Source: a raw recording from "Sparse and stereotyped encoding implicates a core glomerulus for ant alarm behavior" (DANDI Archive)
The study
The authors image odour-evoked calcium signals in the antennal lobe, the brain's first smell centre, of living clonal raider ants (Ooceraea biroi). They ask how alarm pheromones are represented across its glomeruli and how alike this is between individuals. Ants received alarm pheromones, general odorants or paraffin oil (negative control).

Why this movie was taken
It is one of many recordings in the unilateral alarm pheromone set, not chosen for what it shows. A worker 97-104 days into adulthood receives 3% 4-methyl-3-heptanone, an alarm pheromone, from 2.3 to 7.3 s. GCaMP6s in olfactory sensory neuron axons (ObirOrco-QF2, 15xQUAS-GCaMP6s) brightens as calcium rises. Right antennal lobe by two-photon microscopy; up is lateral, right is anterior, though the picture may be rotated or mirrored. Left: fluorescence, dim planes brightened. Right: largest dF/F among planes against the first two volumes, black 0% or less to white +150%; falls are not shown. Both are projected from 8 of 33 planes (35-140 µm deep), so depth is lost. 40 volumes, about 1.2 s apart, 0-47.18 s; 0.385 µm per pixel. Sideways movement was corrected; remaining movement or depth drift can cause speckle, patches or bright edges at right. Bleaching was not corrected.

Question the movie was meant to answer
Does calcium in the antennal lobe change around the odour pulse, and if so where, when and for how long?

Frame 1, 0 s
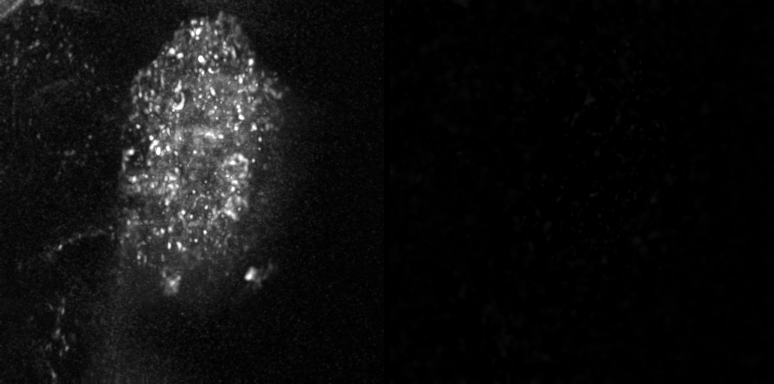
The olfactory sensory neurons of this ant send their axons from the antenna into the antennal lobe, where they end in glomeruli, compact knots of synapses with projection neurons and local interneurons. In insects generally, neurons sharing an odorant receptor converge on the same glomerulus, so an odour's identity can be read from which glomeruli become active; clonal raider ants have roughly 500. When an odorant opens receptor–Orco channels, spikes travel to the terminals and calcium enters through voltage-gated channels. GCaMP6s here reports that presynaptic calcium in Orco-expressing neurons, so it shows the input to the lobe rather than the output of its projection neurons. The experiment asks whether 4-methyl-3-heptanone recruits a few glomeruli or many, and for how long.

The odour has not yet arrived, so the lobe is at rest. Its sensory axons already fluoresce, filling an elongated neuropil in which a few rounded, bright-rimmed outlines along one margin are probably individual glomeruli. The many bright specks may be terminal swellings, indicator aggregates or autofluorescent granules, and their brightness alone does not indicate firing. The change map is nearly black, as expected because this volume helps define the baseline, so it cannot rule out steady spontaneous activity.

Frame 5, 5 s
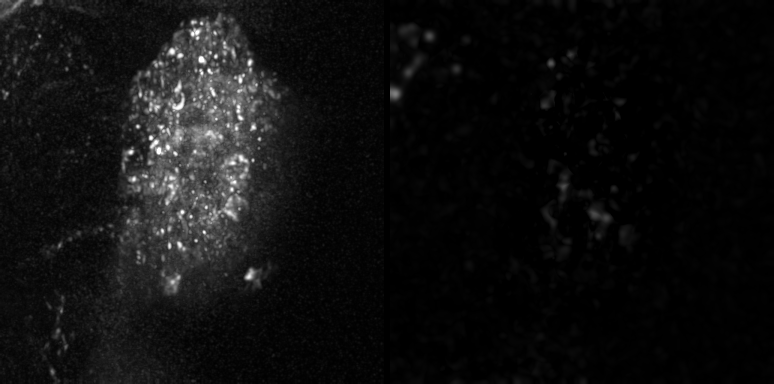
The pheromone is now on, and the first convincing calcium rise is only just beginning, in one small group of sensory axons toward the tapered end of the lobe. Their raw fluorescence reaches about 12% above baseline at 5 s while the lobe as a whole dims slightly. A lag of roughly 2.5 s after the pulse starts leaves time for odour to reach the antenna, open receptors and send spikes to the terminals. In two other trials with this ant, the same site also begins to rise in this volume.

Two or three weak patches in the broader half are less likely to be pheromone input. They are already present at 2 s, almost as the pulse begins, and gain neighbours by 5 s without exceeding about +45%. A companion study took its first five volumes as baseline because responses were typically not detected before then (PMC11265976), and the strongest of these sites stays dark early in both other trials, even at 48% pheromone. Specks around the central band also fade in the raw lobe, and patches appear outside it at 5 s, so a small depth shift is the likelier cause, though weak early input cannot be excluded.

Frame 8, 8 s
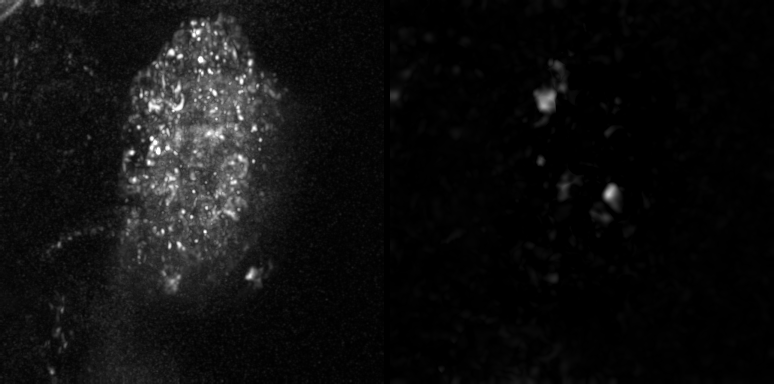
Two small groups of sensory axons have now taken up calcium strongly, which makes a sparse, glomerulus-specific response to 4-methyl-3-heptanone convincing. The group toward the tapered end, barely raised at 5 s, climbs sharply by 6 s and then more slowly, and its raw fluorescence stands about 45% above baseline at 8 s. The second, in the broader half, first stands out at 6 s and climbs through 8 s, when a cluster of its terminals brightens in the raw lobe too, while its earlier neighbour fades. They are roughly 9 and 7 µm across and keep their positions, each probably one glomerulus receiving axons that share a receptor.

The same two sites respond in two other trials with this ant, again with the tapered-end group leading, and a similarly placed pair responds in another ant. Movement would hardly repeat that pattern, and here the patches outside the lobe fade as both sites strengthen. The lead could reflect receptor affinity, different neuron dynamics or presynaptic inhibition. The pulse ended at 7.3 s, yet both remain bright; lingering odour, continued firing or slow GCaMP6s decay could explain this.

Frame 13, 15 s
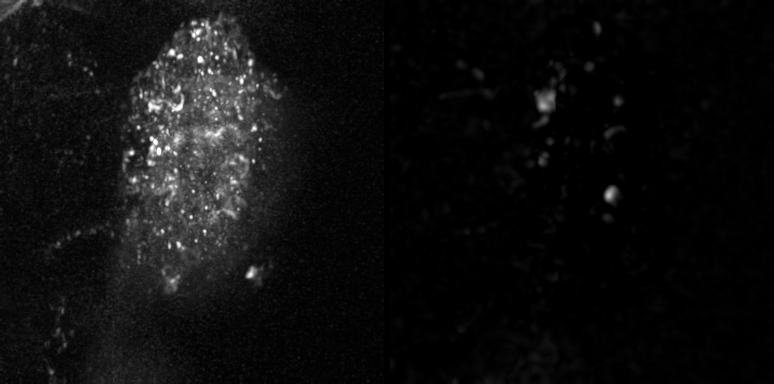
Calcium stays raised in the two main groups of sensory axons more than 7 s after the pheromone pulse ended, while weaker signals between and beside them die away. The group toward the tapered end stays close to its peak, and the one in the broader half loses about a fifth of its rise and shrinks; both hold their positions. The early patches in the broader half are almost gone by 12-13 s. Since they began almost with the pulse, their loss is not clear evidence that axons have stopped firing; a settling of the tissue could also remove them.

GCaMP6s usually decays within a few seconds, so slow indicator kinetics alone poorly explain the two plateaus. Pheromone lingering at the antenna or prolonged receptor firing is more likely. In two other trials with this ant, both sites also stay raised at this time.

Small spots and a thin streak build up along the lobe's edges and outside it, which suggests some slow depth drift. It may add to the plateaus but is unlikely to create them, because they keep the outlines they had when they rose with the pulse.

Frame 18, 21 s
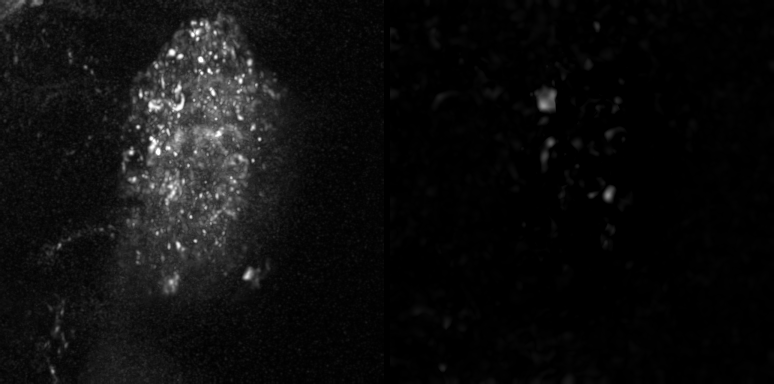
Calcium in the two main axon groups is declining gradually, faster in the group in the broader half. That group did not hold steady: it has waned since about 10 s and is down to roughly half its peak at 21 s, with a smaller patch. This fits firing that is winding down while terminals pump calcium out. The group toward the tapered end has lost about a third of its peak rise but keeps its compact outline.

The whole lobe has meanwhile lost nearly a fifth of its fluorescence, probably by bleaching and drift, and most in the broader half. Measured against its dimmer neighbours, the tapered-end group has lost little and the broader-half group not much more. Part of the fading on the change map is therefore not calcium clearance. In a 48% trial with this ant the broader-half group does decline first, which suggests that its receptors or terminals really differ.

Weaker spots along the lobe margin come and go between volumes, with a brief scatter at 17 s, so they look like movement of bright specks rather than new responses. The streak outside the lobe fades by 21 s while the tapered-end patch stays, which again argues against shared drift holding it bright.

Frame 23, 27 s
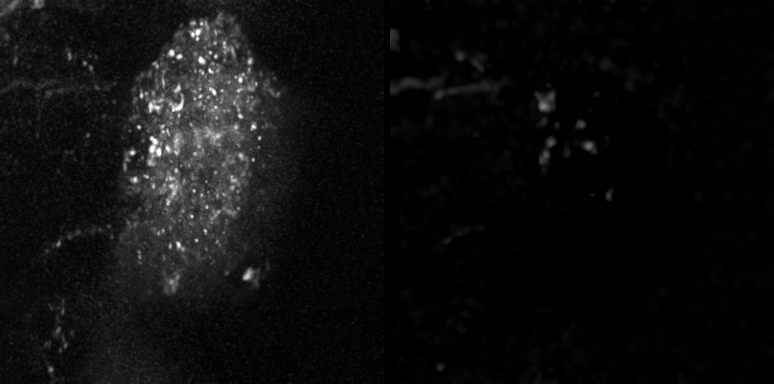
The response to 4-methyl-3-heptanone is nearly gone from the change map in one axon group and clearly waning in the other, about 20 s after the pulse. The group in the broader half drops to a small remnant at 22 s and is fainter still by 27 s. The lobe dims in the same volume at 22 s, so that step probably mixes calcium clearance with movement or bleaching. The group toward the tapered end declines smoothly from 21 to 27 s, losing about a third of its remaining signal and some area, without a sudden drop. Sensory firing that runs down slowly would explain this, although the dimming of the lobe again exaggerates it.

Tissue also seems to shift in depth. From 25 s a thin strand outside the lobe, perhaps a trachea or nerve branch, comes into view in the raw fluorescence as well as the change map. Spots around the central band strengthen together with it by 27 s, so they are more likely displaced bright specks than newly recruited glomeruli. A late second wave of odour input is therefore not supported.

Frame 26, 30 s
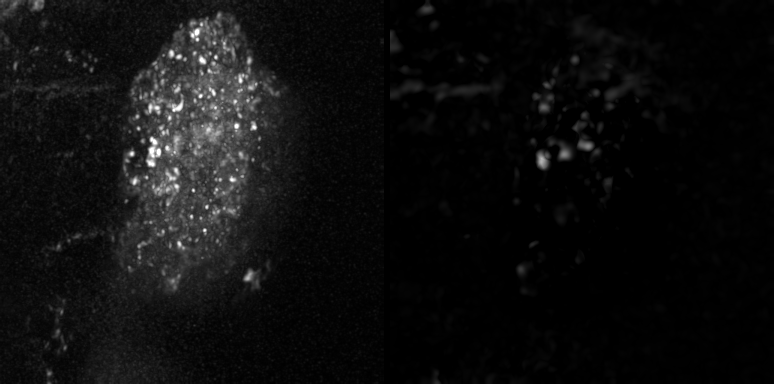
The original response keeps fading on the change map: the broader-half axon group is back near its starting level by 29 s, and the group toward the tapered end becomes a weak, broken patch by 30 s. This fits sensory firing winding down and terminals clearing calcium more than 20 s after the pulse, but the lobe is now about a fifth dimmer than at the start, so some residual calcium could hide below that level.

Meanwhile, three spots around the central band strengthen and become the brightest in the lobe. Displacement explains them best. They form curved, changing pieces beside very bright specks, and the band itself changes shape in the raw fluorescence. In another 3% trial with this ant, the same places brighten together with patches across the whole lobe as the tissue shifts; in a 48% trial with a steadier lobe they stay almost dark, although a pheromone-driven late response should be at least as strong there. At 30 s, many small spots appear at once across the lobe, with diffuse patches beyond its edge, which again points to a tissue shift rather than broad recruitment of glomeruli.

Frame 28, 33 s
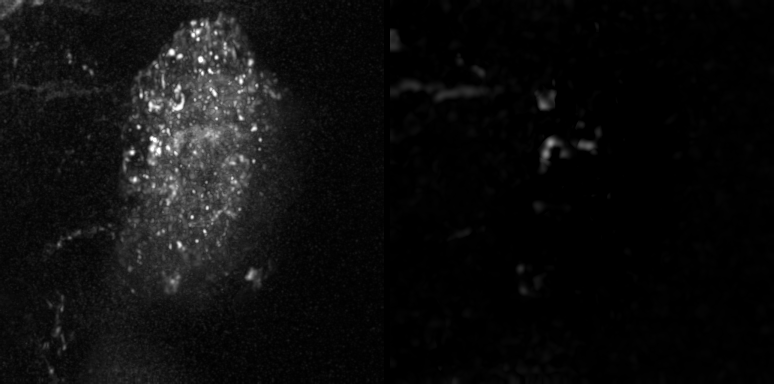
Calcium in the sensory axons toward the tapered end is probably still above baseline about 25 s after the pulse. Their patch stays weak and broken at 31 s, then regains a brighter, more compact outline at 33 s, with no second stimulus to explain it. That recovery comes just as the many small spots across the lobe and the diffuse patches beyond its edge vanish together, and as the raw lobe shows a different set of specks and a sharper central band, more like its state before the pulse. The tissue has probably moved back in depth within one volume, bringing this glomerulus closer to its baseline plane. I therefore read too much calcium clearance into its fading by 30 s; part of that was probably displacement.

Around the central band, the two nearest spots give way in the same volume to a hollow arch, while the third stays in place as a short bar. Terminals of a glomerulus would not rearrange that fast, so this supports displaced bright structures over delayed firing. The broader half shows only faint patches, with no sign of renewed input.

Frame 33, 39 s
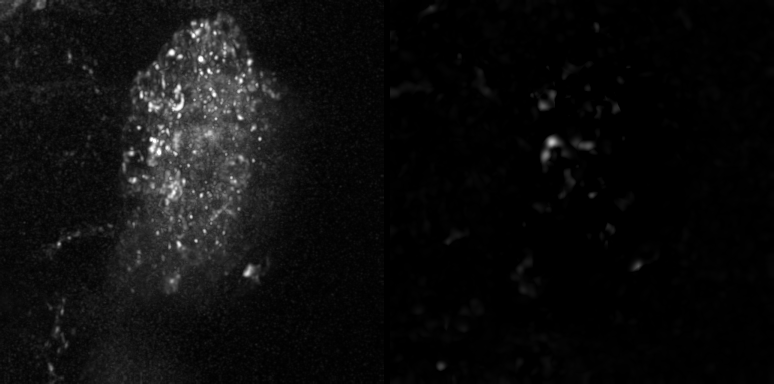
The sensory axons toward the tapered end probably still hold some calcium more than 30 s after the pulse. Their patch drops back in one volume at 34 s and then stays faint and broken, without a clear further decline to 39 s. The lobe around them has lost almost a fifth of its starting fluorescence, so an unchanged signal here means that they remain brighter than their neighbours by about half the excess seen at the peak. That is near the limit of what drift produces elsewhere in the lobe, so movement may contribute. The same site stays raised this late in two other trials with this ant, which makes slow firing or slow calcium clearance plausible. The former responders in the broader half show no renewed input.

The other changes look mechanical. At 35 s, a clump of bright axons below the central band brightens in the raw fluorescence and the change map together with structures outside the lobe; the bright body beside its broad end then vanishes from the map at 36 s and returns by 38 s. Such back-and-forth changes in separate tissues suggest movement in depth, perhaps from muscles or pulsing hemolymph. The arch beside the central band persists without a new stimulus, and I still read it as displaced bright structure.

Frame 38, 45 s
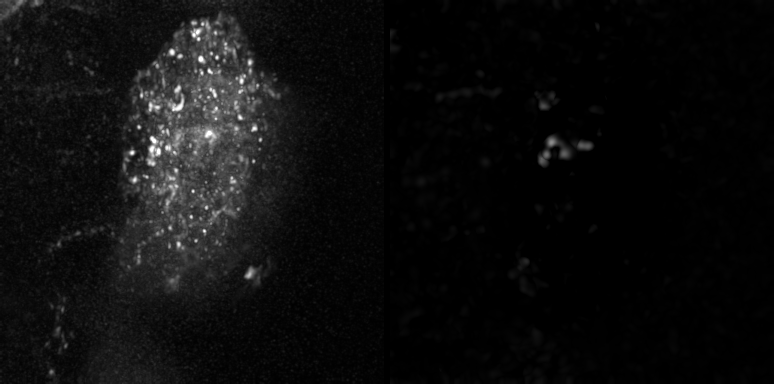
The lobe shows no renewed input nearly 38 s after the pulse, but one glomerulus has probably not returned to rest. The axons toward the tapered end keep a weak, broken patch that no longer declines. Bleaching alone would pull it steadily down, so the plateau suggests that their terminals still hold more calcium than before the odour; the same site stays raised this late in two other trials with this ant. A small lasting displacement could add to it. The broader-half group stays at baseline on the change map.

By 41 s, the axon clump below the central band dims in the raw fluorescence, as its curved patch, the scattered spots and the body beside the broad end all leave the change map. Such a shared loss supports tissue moving in depth. A bright knot in the central band, which had dimmed earlier, also regains its starting brightness by 45 s, as expected if it re-enters its plane.

The arch and bar beside the band survive that shift and remain the strongest signal, nearly closing into a ring by 45 s. A lasting local displacement remains likelier than calcium around a glomerular rim, because the same places brighten with tissue shift in another 3% trial and not with stronger odour.

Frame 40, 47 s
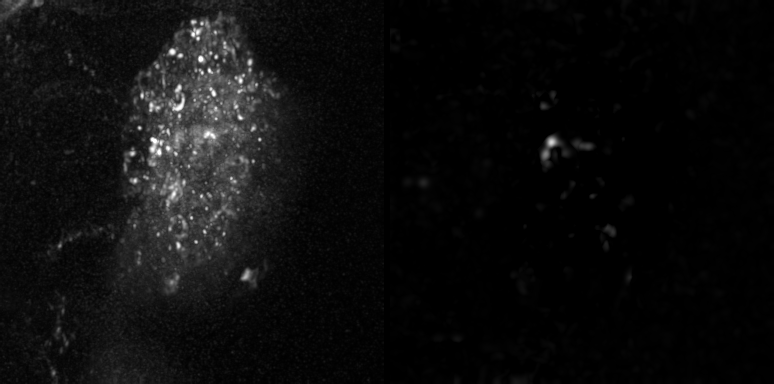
The broader-half response has returned to baseline on the change map, while the sensory axons toward the tapered end may not have fully recovered 40 s after the pulse. In the last volume that patch drops to two or three faint fragments, but the axons are still about a quarter brighter relative to their neighbours than before the odour. Because the surrounding lobe has dimmed by a fifth, the change map understates any calcium left there; movement prevents an exact estimate.

Small new spots appear across the broader half at 46-47 s, including a patch beside the branched axon bundle. In the raw fluorescence, the fine axons there rearrange and a rounded outline, probably a glomerular rim, sharpens nearby. That rim barely registers on the change map, so tissue moving in depth explains the spots better than renewed odour input. The arch beside the central band reopens and its bar dims, so the near-closure at 45 s does not support a glomerular rim filling with calcium.

Overall, the movie supports two small input zones active from 5-6 s. Their recurrence in two other trials with this ant makes movement an unlikely source, though it leaves their exact durations uncertain. Without a paraffin-oil trial to compare, odour specificity remains untested here.

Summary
Olfactory sensory axons carry odour signals into the antennal lobe, where terminals sharing a receptor are thought to converge on the same glomerulus. GCaMP6s reports calcium in these axons, so the movie shows input to the lobe rather than projection-neuron output. Before the pulse, the change map is nearly flat. Weak patches in the broader half appear at 2 s, almost with the 4-methyl-3-heptanone pulse, and are probably movement. From 5-6 s, two glomerulus-sized zones rise, first one toward the tapered end and then one in the broader half, while most of the lobe shows little rise. Both outlast the pulse and remain clear at 15 s. The broader-half zone wanes from about 10 s and is only a remnant from 22 s. The tapered-end zone weakens more slowly, rebounds briefly at 33 s as the tissue shifts, then stays faint, with fragments at 47 s. From about 27 s, spots beside the central band strengthen, form an arch and bar at 33 s, and become the strongest signal. They are probably displaced bright structures.

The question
Largely answered for where and when, less so for how long. Calcium rises in two small axon zones, roughly 9 and 7 µm across, beginning during the pulse (5-6 s) and still clear at 15 s. The same two sites respond in another 3% trial and a 48% trial with this ant, and a similarly placed pair responds in another ant, which supports a sparse response, as reported for this pheromone (PMC11265976). On the change map, the broader-half zone is near baseline by 27-29 s and the tapered-end zone is weak by 34 s. The lobe dims by about a quarter, so these times probably underestimate duration; relative to its neighbours, the tapered-end zone stays raised to the end. Movement, strongest around 30-33 s, adds uncertainty. Depth projection prevents an exact glomerulus count, falls are hidden, and without a paraffin-oil trial this recording cannot show that the pheromone itself caused the rise.

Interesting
First, both input zones outlast a 5 s pulse by more than 10 s. Lingering odour, slow receptor deactivation or weak adaptation could explain this. I am confident that calcium persists, because it also does so in two other trials with this ant. At 48% the broader-half zone clearly fades first while the tapered-end zone stays high to the end; here the difference is small once local dimming is considered. A measured odour profile and antennal recordings would help.

Second, the spots that become the late arch and bar also brighten in the other 3% trial, where patches across the lobe show a large tissue shift, but stay almost dark at 48% in a steadier lobe. That favours displacement over delayed firing. Plane-by-plane registration alongside a calcium-insensitive red marker would settle it.

Third, raw fluorescence dims by about 30% in the broader half and 20% toward the tapered end, and rounded outlines along one margin blur between 0 and 39 s. Bleaching and depth drift are likeliest; suppression of resting input is a speculative alternative. Paraffin-oil trials and signed dF/F could separate them.

